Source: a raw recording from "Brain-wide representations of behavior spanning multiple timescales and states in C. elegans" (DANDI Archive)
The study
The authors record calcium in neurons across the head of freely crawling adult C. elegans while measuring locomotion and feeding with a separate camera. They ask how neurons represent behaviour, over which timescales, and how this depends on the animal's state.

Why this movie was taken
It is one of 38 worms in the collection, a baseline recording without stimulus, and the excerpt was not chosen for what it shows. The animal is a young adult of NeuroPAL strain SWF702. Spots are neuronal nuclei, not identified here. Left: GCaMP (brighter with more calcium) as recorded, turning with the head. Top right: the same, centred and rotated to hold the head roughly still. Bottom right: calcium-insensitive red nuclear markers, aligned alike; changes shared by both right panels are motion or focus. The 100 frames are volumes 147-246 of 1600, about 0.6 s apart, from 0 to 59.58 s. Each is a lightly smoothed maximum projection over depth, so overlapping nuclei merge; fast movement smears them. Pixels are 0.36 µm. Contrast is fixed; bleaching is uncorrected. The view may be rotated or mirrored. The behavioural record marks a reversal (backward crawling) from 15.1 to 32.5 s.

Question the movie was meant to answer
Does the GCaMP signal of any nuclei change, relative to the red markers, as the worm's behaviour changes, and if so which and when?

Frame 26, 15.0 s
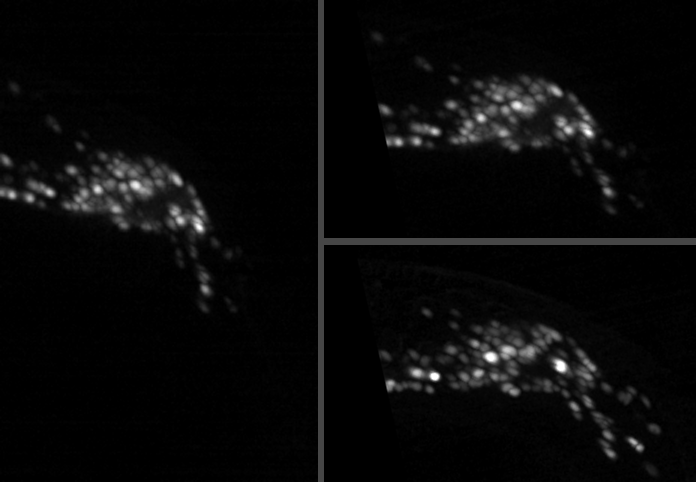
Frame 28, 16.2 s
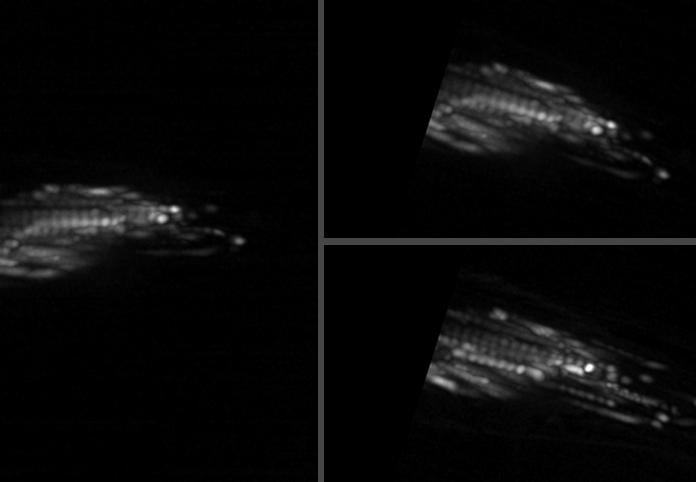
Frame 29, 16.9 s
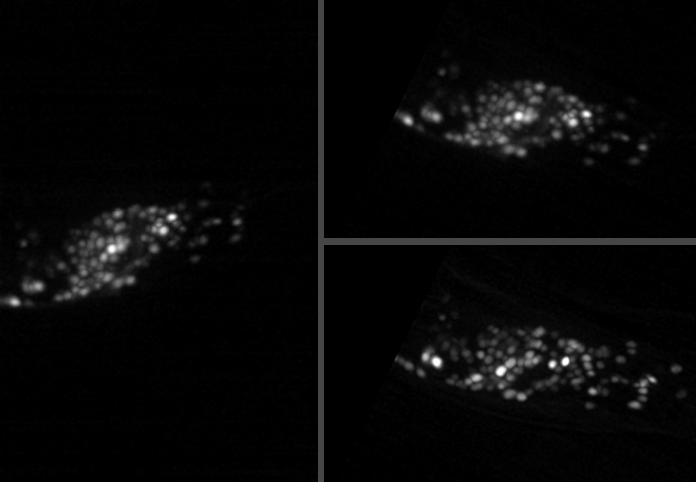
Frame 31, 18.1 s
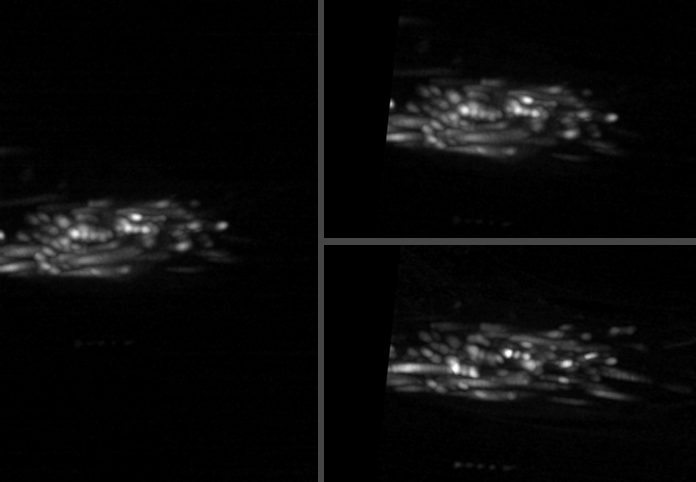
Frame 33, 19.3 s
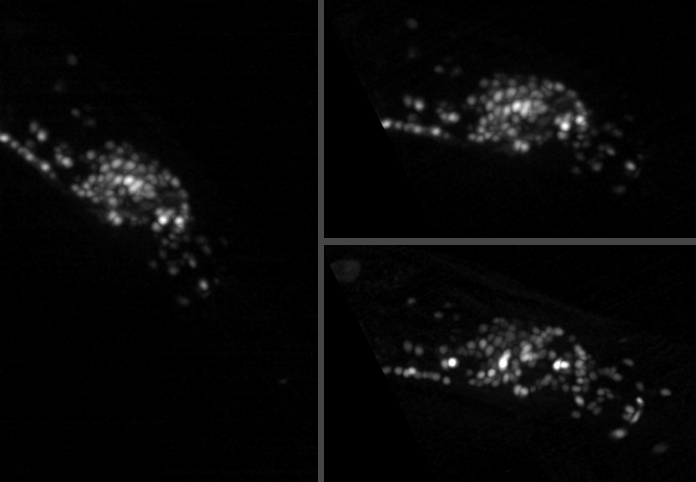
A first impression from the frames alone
The ventral pair's calcium outlasts the reversal far longer than another neuron's loss at onset, so slow reporter decay alone may not explain it. Seen: the posterior neuron loses about 40% of its GCaMP by 15.6 s and is indistinguishable from its neighbours by 16.9 s, under 2 s into the reversal. The ventral pair stays intense until about 36 s, is about twice its pre-reversal level at 45 s and reaches baseline only near 53 s. Both neurons carry the same reporter. Inference: the pair's long tail probably includes continued activity, slow calcium clearance or graded persistent depolarisation, so it could carry a memory of the recent reversal. This questions the notes' statement that reporter and calcium decay best explain the tail. The pair exceeds the display range, so clipping may hide the start of its decay, and decay from a high nuclear GCaMP load can be slower.

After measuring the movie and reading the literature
Two worm neurons fade slowly after backing up
In one backward crawl by one worm, the calcium glow of two neighbouring neurons climbed for about 17 seconds and then took over 20 seconds to fade, while one other neuron with the same sensor dimmed within a few seconds as the crawl began; whether the slow fade is continued activity or just slow calcium removal is untested.

Not tested, and not testable here: whether the slow fade is continued activity or slow calcium removal, and whether it scales with reversal length. The clip is 100 of 1600 volumes with one reversal, and identities and voltage are absent.

What is seen: when this worm backs up for 17 s, one posterior nucleus that is bright in forward crawling goes dark, and two of two adjoining nuclei on the ventral edge light up. The posterior cell's GCaMP falls 41% by 15.65 s and it is no brighter than its neighbours at 16.9 s. Normalised to red, the fall is only 10-15% at 15.65 s and becomes clear by 17-19 s. The time constant is 1.5 s, bootstrap 1.1-6.1 s.

The pair clips the display from about 29 to 35 s. A clipping-aware fit puts its peak near 2200, against a ceiling of 1380. It then fades with a time constant of 8-9 s: 2.05 times baseline at 45 s, 1.4 times at 53 s, baseline near 57 s. Red is steady, and fitting from 39 s, where there is little clipping, gives a similar constant. At matched raw brightness the posterior cell halves in 1.9 s and one ventral nucleus in 8.5 s. The pair also ramps throughout the reversal and stays near peak to about 34.3 s, which the reader did not stress.

What counts against a special memory: three of three other reversal-high sites in this worm also fade slowly (about 10-12 s, wide errors), and one other forward cell had a slow fitted off-time. The fast comparison is thus one cell. One leaky integrator does not fit rise and fall. Light at the body edge fell abruptly at 33-34 s, so a fast first phase under the clipping is possible. In five other worms the ventral tail was repeated in none, mostly because fits failed; two usable reversal-high cells faded in 2-3 s.

The maximum projection can mix overlapping nuclei, which weakens the posterior cell's ratio and floor most. It is an unlikely source of the pair's tail.

Generic reporter decay alone is unlikely but not excluded, since GCaMP7f accumulates in long responses (PMC11457936). The nearest opened work reports AIB, AVA and RIM active in reversals, AIB also in turns (PMC8570696). The source paper, whose declared subject is timescales, could not be read. Verdict: a real difference in time course at one event; the cause is open, and little is clearly new.

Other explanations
1. Slow calcium clearance or nuclear buffering after a large load, activity ending near 34 s: about 35%. For: smooth single-exponential fall, and similar slow fades at 3 other reversal-high sites. Against: the slow ramp, not decisive. Not separable here.

2. Reporter decay, perhaps slower after high calcium: about 20%. For: GCaMP7f is slow and accumulates in long responses, giving apparent integration (PMC11457936); slow fades are common among reversal-high cells here. Against: one posterior cell halves in 1.9 s at matched brightness, and other worms' cells have off-taus of 1.3-2.9 s. The reader's rejection of decay alone thus rests mainly on one fast cell here.

3. Clipping: hides the peak (about 2200 against 1380) and the start of decay, but tau stays 7.4-9.2 s from 39 s on, where there is little clipping. Against a single exponential: light just outside the ventral edge fell abruptly at 33-34 s (ratio 3.96 to 1.37), so a fast first phase hidden by clipping is not excluded, though that measure may follow posture.

4. Projection, focus, motion: the maximum projection merges nuclei in depth. It could contaminate the posterior cell's floor and red ratio; it is an unlikely cause of the pair's tail, which is bright, at the edge, and has steady red.

5. Post-reversal turn activity: may add 1-2 s.

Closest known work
Nearest opened: PMC8570696 (passages). Same: AIB, AVA and RIM are active in reversals, AIB also in turns that follow. Differs: no tail of about 8 s in the passages read. Left as new: only a measured ramp and fade in one unidentified pair at one reversal.

PMC10836760, source paper (tried, not open): same dataset and subject; overlap unknown.

PMC12912725 (opened, passages): same group, same NLS-GCaMP7F imaging; lists reverse- and forward-encoding classes. No post-reversal decay in the passages read.

PMC11457936 (opened, passages): GCaMP7f is slower than GCaMP8f and accumulates in long responses; supports the reporter rival. Tissue differs.

PMC13277833 (opened, passages): neural integrators of aversive stimuli; model half-decay 95 s. Different stimulus and scale.

PMC7014571, PMC8139836 (search openings only): slow nested dynamics; corollary discharge sustaining a motor state.

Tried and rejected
First registration run returned nothing (probably timed out); a faster version worked. A shoulder template for the clipped peak failed through contamination by a neighbour. The edge-light measure disagreed with the clipping-aware fit on an abrupt fall at 33-34 s; unresolved. Frames where the two fitted nuclei differed by more than 40% or fitted badly were dropped, leaving 57 points. A single leaky integrator gave tau 17 s and missed the shape. Most decay fits in other movies were unconstrained or failed. Identity was not assigned.

